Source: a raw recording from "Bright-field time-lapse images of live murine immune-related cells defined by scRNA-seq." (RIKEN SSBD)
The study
The depositors film single live mouse cells in bright field, isolate each with an automated cell picker and profile it by single-cell RNA sequencing, which gives its type. One set covers three cell lines (T cell, leukemia, hematopoietic progenitor); another covers primary blood CD4+ T, CD8+ T and B cells.

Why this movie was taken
It is one of many recordings linking a cell's appearance over time to its sequenced type; it was not chosen for any event. This cell was typed as the leukemia line; the three lines appear to have been imaged as a mixture (inferred from the file name). No treatment or control is recorded. Single panel, greyscale transmitted light, 20x objective, one focal plane. There is no reporter: brightness is optical contrast and depends on focus. 30 frames, 1 min apart, 0 to 29 min. The field is 32 x 32 µm, enlarged 4x to 0.08 µm per pixel from 0.32, so fine detail is limited. The crop appears re-centred on the cell in each frame (inferred), so travel cannot be measured and other objects may shift with the crop. Any other cell in view is of unknown type.

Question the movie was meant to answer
What do the shape, outline and internal texture of a cell of this type look like over half an hour, and do they change?

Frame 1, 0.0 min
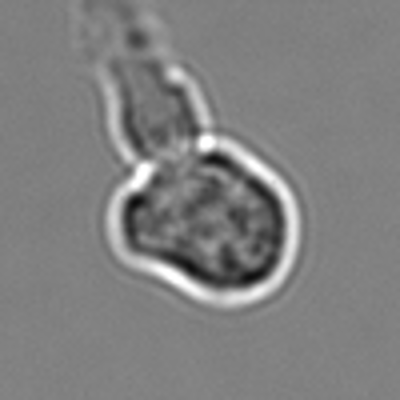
The subject is a single living mouse leukemia-line cell: a plasma membrane over a contractile actomyosin cortex, enclosing a probably large nucleus and a cytoplasm with organelles and granules. Unlabelled contrast comes from refractive index and focus, so the nucleus cannot be told apart here. In blood-lineage cells generally, cortical tension pulls the cell round, while actin polymerisation pushes out protrusions and local weakening of the cortex lets pressure drive blebs. The recording asks how far the balance of these forces, and the internal texture, shift over half an hour in a cell whose type is known from its RNA.

The cell begins polarised rather than round. Its main body, about 14 µm across, is thick and sharply bounded, with a mottled interior that fits a crowded cytoplasm and an intact surface. One flank is gently indented, so cortical tension is not rounding it evenly. On one side the body narrows to a neck about 5 µm wide and joins a smoother, paler extension, which fades into a faint, thin or out-of-focus sheet. The interior looks continuous through the neck, so this is probably the cell's own protrusion, a leading lamella or a trailing tail. A neighbouring cell pressed against it is also possible; one frame shows neither direction nor ownership.

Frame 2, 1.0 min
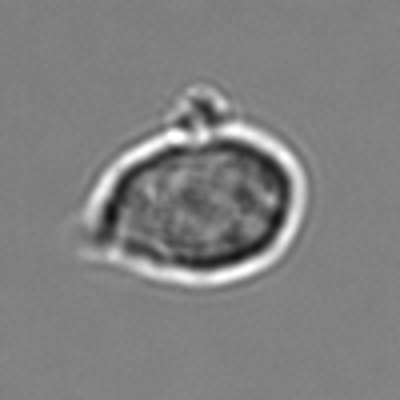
The cell has probably pulled in its long extension within a minute and begun to repolarise. Where the neck joined the body, only a crumpled knob about 4 µm across remains, and the broad process and its faint sheet beyond are gone. The body has become a smoother oval, roughly 16 by 11 µm, and its indented flank now bulges outward. This fits actomyosin contraction driving cytoplasm back through the neck while surplus membrane folds up at the base. Losing at least 6 µm in a minute is plausible for an amoeboid blood-lineage cell. A neighbour that detached and crawled away would also fit, but the remaining knob slightly favours the cell's own process.

Away from the knob, the body now tapers to a point with a faint, thin fringe, possibly a new actin-driven protrusion or a trailing attachment. The interior mottling has rearranged, as expected when organelles move with flowing cytoplasm, though a change in focus could contribute.

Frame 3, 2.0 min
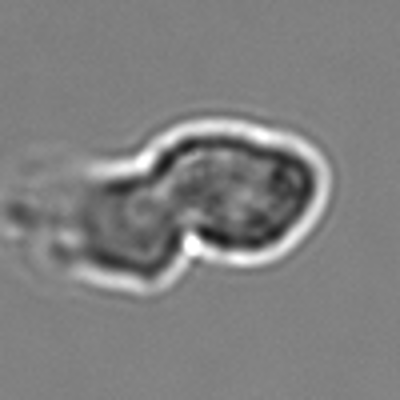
The cell has swung back from retraction to extension, sending a broad protrusion out of the pointed end where only a faint fringe lay a minute ago. The new lobe is about 8 µm wide, nearly as broad as the body behind it, and joins that body through a waist of roughly 7 µm, cut by a sharp cleft on one flank. The body has slimmed to about 9 µm as the lobe grew, and mottled texture continues through the waist, so cytoplasm has probably flowed into the lobe, driven by cortical contraction behind and actin assembly at the front. Beyond the lobe, a faint, uneven margin reaches the edge of view, perhaps a thin ruffling sheet.

Growth from the taper favours a new protrusion over a trailing attachment there, and strengthens the reading of the first extension as the cell's own, though a neighbour moving back into contact is not excluded. The crumpled knob has gone, probably resorbed. A division furrow is unlikely, since the earlier neck vanished within a minute.

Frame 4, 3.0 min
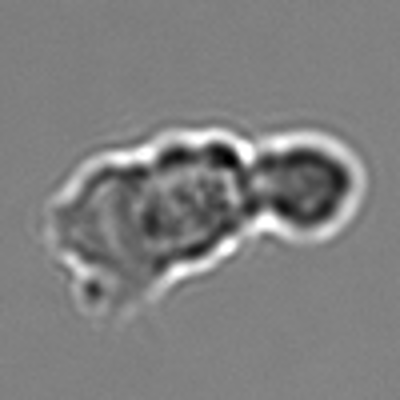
The cell has probably poured most of its contents forward into the lobe, turning the former protrusion into the main body and leaving the old body as a shrinking rear. The front part is now about 15 µm long and holds the dense mottling. The rear is a smoother, rounded lobe about 7 µm across, behind a waist narrowed to roughly 4-5 µm and now pinched on both flanks. In migrating lymphoid cells, such a waist can pass backward as actomyosin squeezes cytoplasm, and eventually the nucleus, toward the front. Where the nucleus lies here cannot be seen.

The front has a scalloped outline and pale oblique ridges, consistent with a flattened, ruffling sheet. The small ringed spot at its margin may be a folded edge, a small bleb or a particle.

This redistribution makes a moving neighbour less likely. A large bleb at the rear remains possible, while the unequal, differently textured halves argue further against division.

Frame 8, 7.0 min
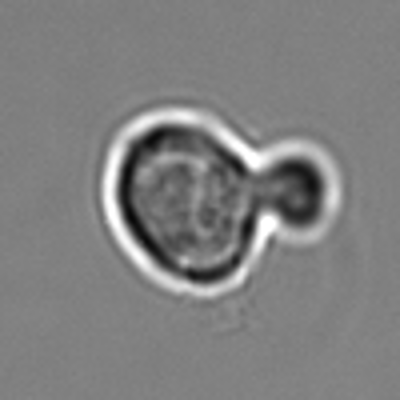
The cell keeps one front-rear axis while its front repeatedly extends and collapses, so it is probably crawling with a persistent tail, like the uropod of migrating leukocytes. The front first drew back into a blunt body with crumpled membrane at one corner while the tail lengthened. It then spread again into a thin, pale sheet, probably actin-driven, stretching the cell to about 30 µm. Within the last minute the sheet collapsed, leaving a rounded body of 12-15 µm and a tail knob of about 5 µm. Adhesion loss followed by cortical contraction could explain that speed.

As the front thinned, a mottled, rounded compartment 8-9 µm across showed between sheet and tail, and its pale outline persists. It is probably the nucleus, which I had said could not be distinguished.

The knob's persistence for four minutes makes a transient rear bleb less likely. The waist has not swept the rear away as I suggested: the tail lengthened, then shortened.

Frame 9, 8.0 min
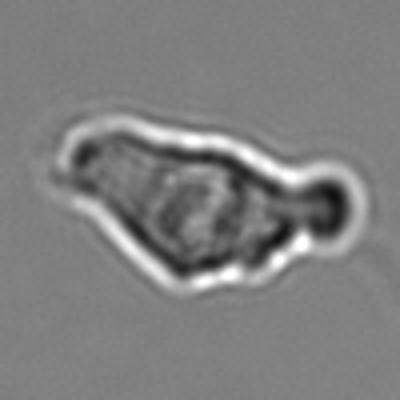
The cell has started another protrusive cycle from the end opposite its tail knob, so the collapse a minute ago was a reset rather than a loss of polarity. The rounded body has drawn out to about 22 µm including the knob, and a finer-textured lobe roughly 5 µm wide now leads it. Actin assembly at the tip, with cortical contraction squeezing cytoplasm forward, would explain such rapid growth. The sharp edge is interrupted at the tip, where a faint margin suggests a thin or ruffling membrane.

The mottled compartment I took for the nucleus lies mid-cell, behind the new lobe, with cytoplasm tapering behind it to the tail. This fits a leading lobe advancing ahead of a bulkier nucleus, though its outline is less clear now and may be deformed or tilted. The rear flank has crumpled beside the neck, probably as contraction there leaves surplus membrane. The knob persists, slightly smaller, supporting a uropod-like tail; whether the cell moves forward cannot be measured here.

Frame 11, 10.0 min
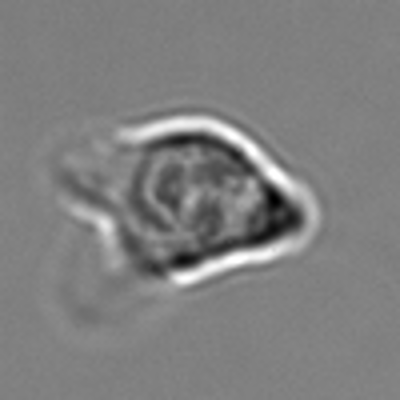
The cell has taken in its tail knob while throwing out a new, faint front, completing a retraction at one pole and a spread at the other. A minute ago the tail was a broader stub about 7 µm long, its neck widened and the front blunt and thick-edged. The stub and neck have since merged into a tapered rear cone. Contraction there has probably pushed cytoplasm forward, perhaps after adhesion was lost. The rear pole therefore persists, but the knob I treated as a lasting tail is dismantled and rebuilt.

At the front, two faint lobes flank a folded edge: one continues the old axis, the other fans to the side. Their low contrast fits thin, actin-driven lamellae, but their rims are much more blurred than the crisp sheet at 6 min. They may therefore rise out of the focal plane as raised flaps, and out-of-focus blebs remain possible. Two competing fronts could precede a turn.

Behind them, a curved pale boundary again outlines the rounded compartment, which strengthens its reading as the nucleus. The small ring at the neck a minute ago, a vacuole or membrane fold, is no longer distinguishable.

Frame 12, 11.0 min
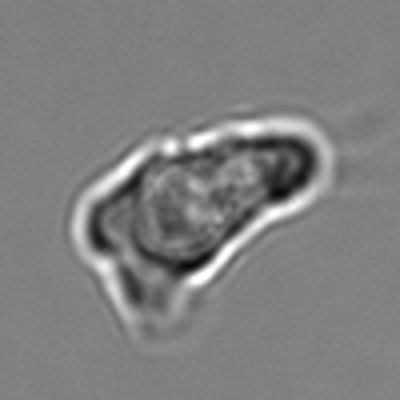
The cell is probably starting a turn, since only one of its two competing fronts still looks thin and active. The lobe on the old axis has become a blunt bulge with a thick, sharp edge, as if its lamella stalled and drew back or filled with cytoplasm. The side lobe has narrowed to a process roughly 5-6 µm wide, and its faint tip fits a thin actin-driven margin. It too has lost breadth, so its dominance is not settled.

The rounded compartment, probably the nucleus, lies at the base of both lobes, with grainy cytoplasm behind it. The rear cone has become a rounded lobe about 6 µm wide with a slight waist, again showing that the tail is rebuilt rather than fixed. Faint streaks beyond it could be retraction fibres, which would suggest forward travel, or out-of-focus material. The flank opposite the side lobe has become beaded, probably because contraction is folding surplus membrane there.

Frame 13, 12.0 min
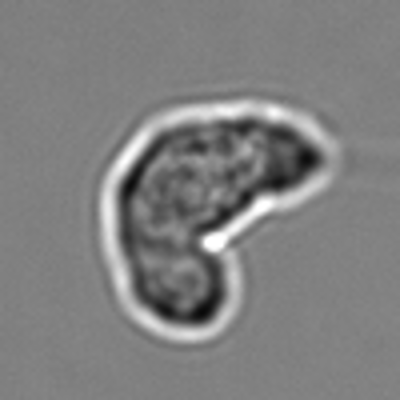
The cell has committed to the turn: the side lobe has won, and the blunt lobe on the old axis has been absorbed into a smooth outer curve. The winning process has broadened from 5-6 µm to about 8 µm. Its thin, faint margin has given way to a thick, rounded, sharp-edged tip, so cytoplasm has probably been squeezed into it by cortical contraction elsewhere. At this moment it looks more like a pressure-filled lobe than a spreading lamella.

The body now bends sharply around a cleft on its inner flank, where the membrane is probably folded. The beaded outer flank has smoothed, as if its surplus membrane was drawn into the growing front. A darker band separates the lobe from the mottled main body, and the nuclear outline is no longer clear, so whether the nucleus has begun to follow is unknown.

The rear has narrowed to a point, with faint streaks still trailing from its tip. Their persistence there modestly favours retraction fibres over out-of-focus material.

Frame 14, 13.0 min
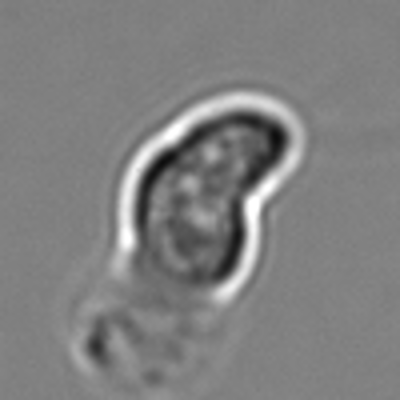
The cell has nearly completed its turn: the winning side lobe has become a new faint front, and the body has straightened behind it. Where that lobe had a thick, sharp edge a minute ago, a pale protrusion about 12 µm wide now reaches roughly 9 µm ahead of the body. Actin assembly probably spread it, so the pressure-filled lobe I described was a brief stage. Its blurred rim, unlike the crisp sheet at 6 min, suggests that it rises out of the focal plane rather than lying flat. Dark patches and oblique ridges within it fit ruffles or folds, though out-of-focus blebs remain possible.

The deep inner cleft has opened into a shallow notch, as expected if the rear swings into line with the new front. A curved pale boundary again outlines a rounded compartment, now at the front's base, so the nucleus has probably followed the turn. The pointed rear has rounded into a lobe about 7 µm wide, probably by cortical contraction. A faint streak still leads away from it, so the attachment behind, if that is what it is, has outlasted the turn; its identity as a retraction fibre remains unproven.

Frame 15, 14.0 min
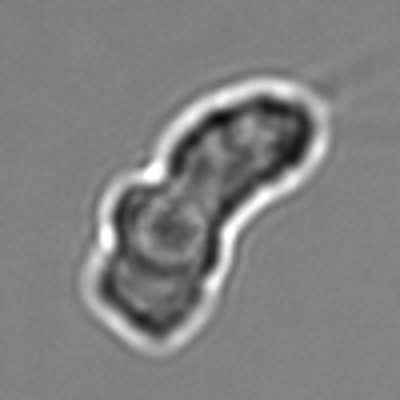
The cell has filled or drawn back its faint front and is now strung out into three segments, so the spreading phase lasted only about a minute. Where the pale sheet lay, a sharp-edged, blunt-pointed lobe about 9 µm wide now leads. Cytoplasm has probably been squeezed into it while its margin retracted, as in the earlier cycles.

Behind it sits a nearly complete rounded compartment, which supports the nucleus having followed the turn. Its ring is only about 5-6 µm across, smaller than I estimated before, so it may be only part of the nucleus in focus, or a large vacuole.

The shallow notch on the outer flank has deepened into a cleft, and with the inner notch it forms a waist about 6 µm wide. Behind this waist the rear has lengthened rather than shortened, probably because it lags on residual adhesions. The streaks beyond its tip remain visible and now diverge, which fits an attachment that still holds the rear.

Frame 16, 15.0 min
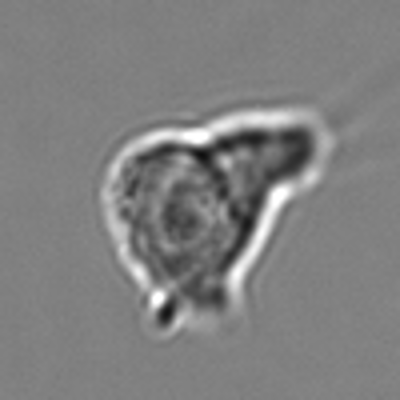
The cell has drawn most of its contents into one rounded body, emptying its rear into a slim tail and collapsing its leading lobe. The rear, the bulkiest segment a minute ago, is now about 5 µm wide behind a cleft, while the body has swelled to 11-12 µm across. Cortical contraction at the rear has probably squeezed cytoplasm past the waist, as I proposed early on. The tail still ends in diverging streaks, so tension on residual adhesions may be keeping it drawn out, which further favours retraction fibres.

Within the body, nested curved boundaries now surround the central ring, the outermost about 8-9 µm across. The smaller ring I measured last time therefore probably lies inside a larger nucleus, perhaps as a nucleolar region, although defocus can also produce rings.

At the front, only a dense knob about 2 µm across and a faint margin beside it remain. They could be folded remnants of the lobe or the start of another thin protrusion.

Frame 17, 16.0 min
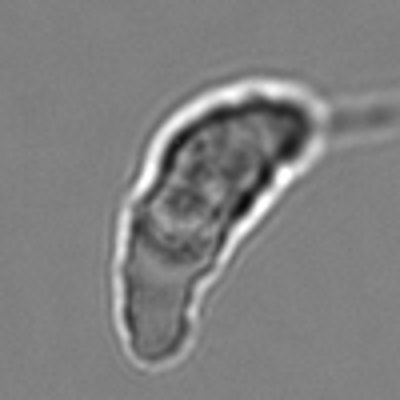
The cell has begun another advance, pushing a smooth lobe about 8 µm long and 5 µm wide from the pole where only a knob and faint margin remained. A curved border separates this clear lobe from the granular body, so organelles have been excluded or have not yet followed. The knob's folded membrane was probably drawn into it. The lobe is crisp-edged and pale, like the sheet at 5-6 min and unlike the blurred fronts at 10 and 13 min, and its halo is thinner than the body's. This slightly favours a thin, actin-driven protrusion lying in the focal plane, but a clear bleb inflated by pressure would also exclude granules, and sharpness alone cannot decide.

The body has narrowed to 8-9 µm and absorbed the slim tail into a blunt, mottled rear, giving a curved cell roughly 25 µm long. The nested rings have given way to several rounded patches, so the nucleus has either deformed with the body or lies in different focus; its outline remains uncertain.

From the rear, the diverging streaks have become one blurred, parallel-sided band 3-4 µm wide. It looks more like an out-of-focus membrane tether or bundled retraction fibres than separate fibres, still suggesting an attachment behind the cell.

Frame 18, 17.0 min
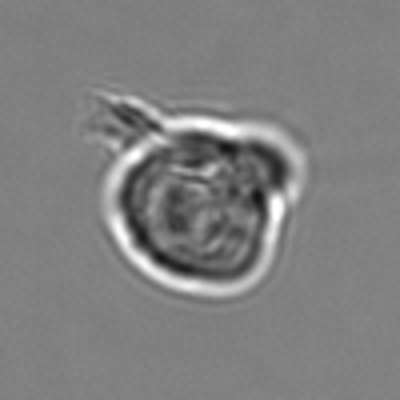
The cell has collapsed its advancing lobe and rounded up, as if cortical contraction has briefly won over protrusion. The curved, roughly 25 µm body is now a compact one about 12 µm across, and granular cytoplasm has replaced the clear lobe. That lobe was therefore withdrawn or filled, so the advance I described was short-lived.

The broad band behind the rear has faded to a faint streak, still leaving the cell on the same side. If it is a tether, it has thinned or moved out of focus rather than clearly released, so its release need not explain the rounding. A blunt bulge about 5 µm wide, set off by a notch, is probably what remains of the old rear.

From another flank, a splayed tuft of fine processes now extends about 6-7 µm. It could be a folded, actin-rich ruffle starting a new front, or retraction fibres left by a withdrawn edge; one frame cannot decide. A bright crease near its base probably marks folded surplus membrane. Deeper in, curved boundaries again outline a compartment about 8 µm across, consistent with the nucleus rounding up with the cell.

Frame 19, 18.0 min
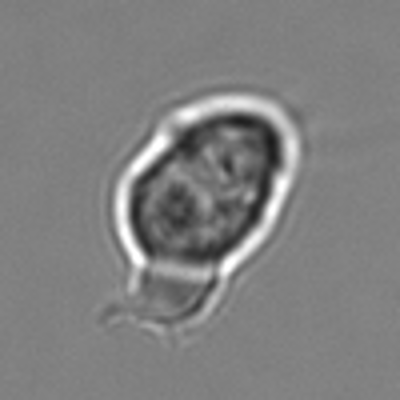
The cell has ended its brief rounding and repolarised, opening a new front opposite the remnant of its old rear. A clear lobe about 7 µm wide and 4-5 µm long has appeared there, while the rear bulge has merged into a smooth, rounded pole and the body has lengthened to about 15 by 11-12 µm. The faint streak still leaves this rounded pole, so the front-rear axis probably survived the contraction and rotation of the whole cell is less likely, though not excluded.

The lobe has almost no granules and meets the thick body at a straight border, so organelles have probably not yet entered. Its wavy, fringed tip and side flap favour a thin, actin-driven ruffling sheet over a smooth, pressure-driven bleb, though one firmer flank suggests pressure may help.

The splayed tuft has gone, leaving at most a shallow notch, so it was either an abortive front or a retracting remnant. A pale arc still encloses a dark, mottled patch toward the new front, possibly part of the nucleus, but its full outline is lost.

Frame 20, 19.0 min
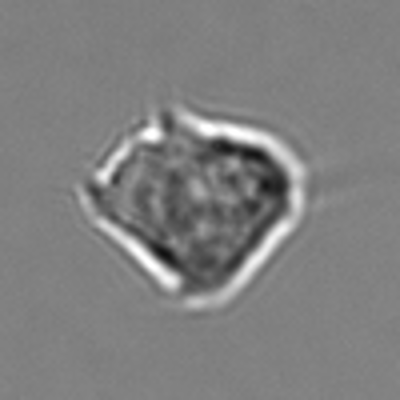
The cell has lost its single clear front and spread into an angular, several-cornered shape, probably with protrusion and tension competing at several sites. The clear lobe has been withdrawn or filled: only a blunt, mottled corner with a weak edge remains there, so that front lasted about a minute. Straight sides between corners suggest cortex pulled taut between adhesions or protrusions.

The flank between two notches, to one side of the old front, now bulges out about 5-6 µm wide. Its finer texture and thinner edge fit a flattening lamella, and small flaps at the notches could be folded membrane or ruffles. It may be the next front, but this is not yet settled. Opposite it, the edge stays thick and dark, and faint diverging streaks extend beyond, consistent with a rear held by retraction fibres. A turn is therefore possible, although cell rotation cannot be excluded.

The interior mottling is now spread throughout, and the arc I tentatively linked to the nucleus can no longer be followed.

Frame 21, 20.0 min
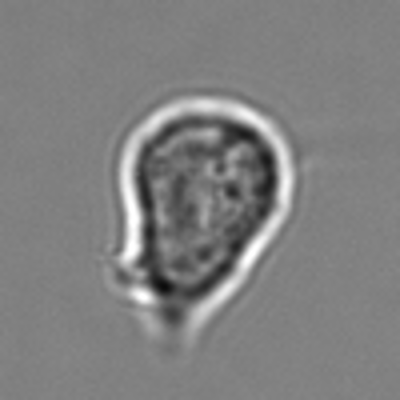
The cell has rounded and tightened most of its surface, confining its thin membrane to one tapered pole. The straight sides and corners have given way to a smooth, thick-edged dome, giving a drop-shaped body about 11-12 by 15 µm. Cortical contraction probably released or overcame the local tension that had kept it angular. The bulging flank has been absorbed, so I was probably wrong to favour it as the next front.

At the tapered pole, where the old front's weak-edged corner lay, a faint process about 4 µm wide and long now extends, beside a small crumpled flap. It could be a reviving front or a tail being drawn out; its narrow base and folded neighbour do not decide it. Streaks are barely visible on their earlier side, arguing weakly against whole-cell rotation.

Pale arcs now run inside much of the thick edge. They may partly trace a large, rounded nucleus, but defocus at the steep cell edge could produce them too.

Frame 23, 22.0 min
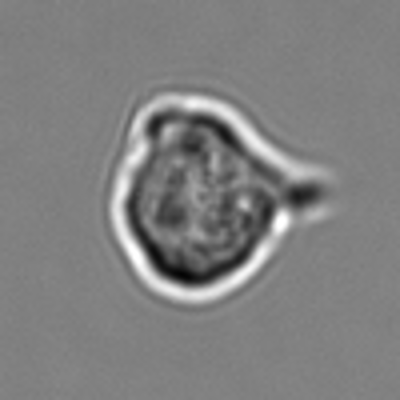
The cell has abandoned its tapered pole and is drawing out a process on the flank where faint streaks lay, so its axis is shifting again. Within the first minute, the process and crumpled flap were withdrawn, while a blunt corner bulged from the opposite flank; by the second, this corner had also been absorbed. Cortical contraction probably pulled both in, making the tapered process short-lived whichever role it had.

The new process first appeared as a thin, out-of-focus strand about 4 µm long. It has since thickened, and the body now tapers into it, perhaps as cytoplasm enters or as an attached rear is stretched. Its origin near the old streaks favours a tail forming around a tether, but a narrow new front is possible.

A dark, elongated patch and neighbouring granules kept their arrangement through the first minute, arguing against whole-cell rotation then. The patch, still recognisable, may lie within the nucleus, though no complete nuclear outline is visible.

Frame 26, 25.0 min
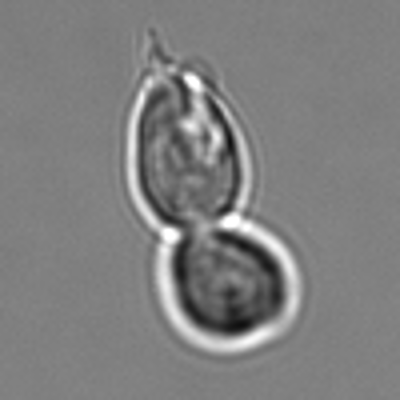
The cell tried several protrusions at once, rounded up, then within a minute became a dumbbell, so contraction probably cleared the competing poles before a single axis formed. At 23 min it had a broadened flank process, a blunt taper and a knob about 2 µm across. By 24 min it was a smooth body roughly 13 µm across, keeping only a thin flap on that flank and a faint tuft near the former taper. My tail-and-tether reading of the flank process now looks doubtful, because it widened like a flap and was withdrawn.

Two mottled lobes, one about 8 µm wide and 12 µm long, the other about 9 µm across, now meet at a narrow waist. Cortical pressure probably drove cytoplasm through a local weak point or contractile ring. Their combined volume, judged from their outlines, is no greater than that of the earlier round cell, disfavouring an added neighbour. Division cannot be excluded, but furrowing within a minute would be unusually fast. The longer lobe carries a spiky tuft and bright internal folds at its far end. These could be retraction fibres at a rear or a folded ruffle at a front, so the direction of the new axis is open; the nucleus cannot be placed.

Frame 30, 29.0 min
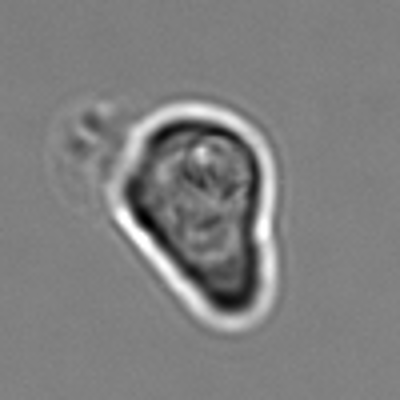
The cell has undone the dumbbell and ends as one continuous, tapered body, arguing strongly against division or a separate neighbour. By 26 min the lobes overlapped at a strongly refracting fold and the body's visible length fell from about 22 to 16 µm, while the longer lobe lost its thick halo. The cell had therefore probably tipped or folded out of the focal plane as well as contracting. By 27 min a granular, round body about 10-11 µm across stood in place of the long lobe, carrying a smoother knob about 6 µm wide in place of the other, formerly about 9 µm. Cytoplasm had probably been squeezed back through the waist toward the lobe that bore the tuft, which makes the knob more tail-like and that tuft less likely to mark a rear, though differing focal heights also affect their contrast. The neck then broadened, and by 29 min body and knob had merged into a teardrop about 16 µm long, as if the cortical constriction relaxed.

A faint, rounded flap with dark folds now extends about 5 µm from the broad end's flank, probably a thin lamella starting another front, although an out-of-focus bleb is possible. The nucleus remains unresolved.

Over the half hour, this leukemia cell kept remodelling within minutes, while its interior stayed mottled but rearranged. Repeated recovery of an intact outline suggests active motility rather than death.

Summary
This leukemia cell behaves as a pressurised, contractile body that keeps breaking and rebuilding its polarity. Actin assembly probably pushes out thin sheets, while actomyosin contraction squeezes cytoplasm into lobes and withdraws failed protrusions; neither protein is labelled. The cell began with a necked extension (0 min), lost it within a minute, then extended the opposite pole and moved its contents into it (2-3 min). From 3 to 9 min it kept a front-rear axis with a tail lobe or knob, while its front collapsed, spread to about 30 µm and collapsed again (4-7 min); the tail was absorbed by 10 min. Two competing fronts resolved into a turn (10-13 min), followed by a three-segment shape (14 min), collection of the contents into one body (15 min) and a clear advancing lobe (16 min). Brief rounding at 17 min gave way to a clear, ruffled front at 18 min, then to shifting, short-lived poles. A dumbbell at 25 min partly tipped or folded out of focus and merged back into one teardrop by 29 min, with a faint flap on its flank. Repeated recovery of an intact outline suggests a living, motile cell, although net travel cannot be measured.

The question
Partly answered. For this one cell, shape and outline change strongly, often between consecutive frames: necked (0 min), elongated with a tail knob (8 min), segmented (14 min), oval with a clear front (18 min) and teardrop (29 min). Its thick edge stays sharp around most of the body but weakens or folds at protrusions. The interior remains mottled while its patches rearrange; a ringed compartment, possibly nuclear, is clearest at 14 min and often lost. Texture is the weaker evidence, because one focal plane cannot separate organelle movement from changing focus or cell height. Two other free leukemia-line cells in this dataset also form tail knobs and change shape within minutes (median length-to-width ratio 1.9 and 1.5, against 1.6 here), whereas one T-line and one progenitor cell stayed rounder (both about 1.1). A restless, elongated shape may therefore be common in this line, but so few cells cannot show that it is specific to it.

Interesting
1. Clear, granule-poor lobes (6, 16 and 18 min) and blurred, faint fronts (10 and 13 min) each fill or retract within a minute or two. The cell may alternate between actin-driven sheets and pressure-driven lobes. The turnover is certain, its mechanism is not. In other cells, leukocytes make mainly polymerisation-driven protrusions when myosin is inhibited, and impairing Arp2/3 increases blebbing (PMC9337749). Image F-actin and membrane every few seconds, with Arp2/3 or myosin II inhibition.

2. The cell forms waists and a dumbbell without dividing (3, 14 and 25-29 min). Local contractile rings could move cytoplasm between lobes, or the nucleus could shape the waist. I am confident that the 25 min dumbbell reversed, but not of its cause. Label myosin II and DNA, and test whether myosin inhibition prevents waists.

3. Faint streaks leave the rear on the same side from 11 to 20 min, through the turn and the rounding at 17 min, and a short process grows near that site at 21-22 min. A similar faint line trails the tail knob at 8-9 min, and another leukemia-line cell carries one behind its tail knob for most of its recording. This favours a lasting trailing tether or retraction fibres over stray material; confidence is moderate, because the streaks are out of focus and their far ends lie outside the view. Use a membrane dye with z-stacks or interference reflection, and compare adhesive with non-adhesive surfaces.

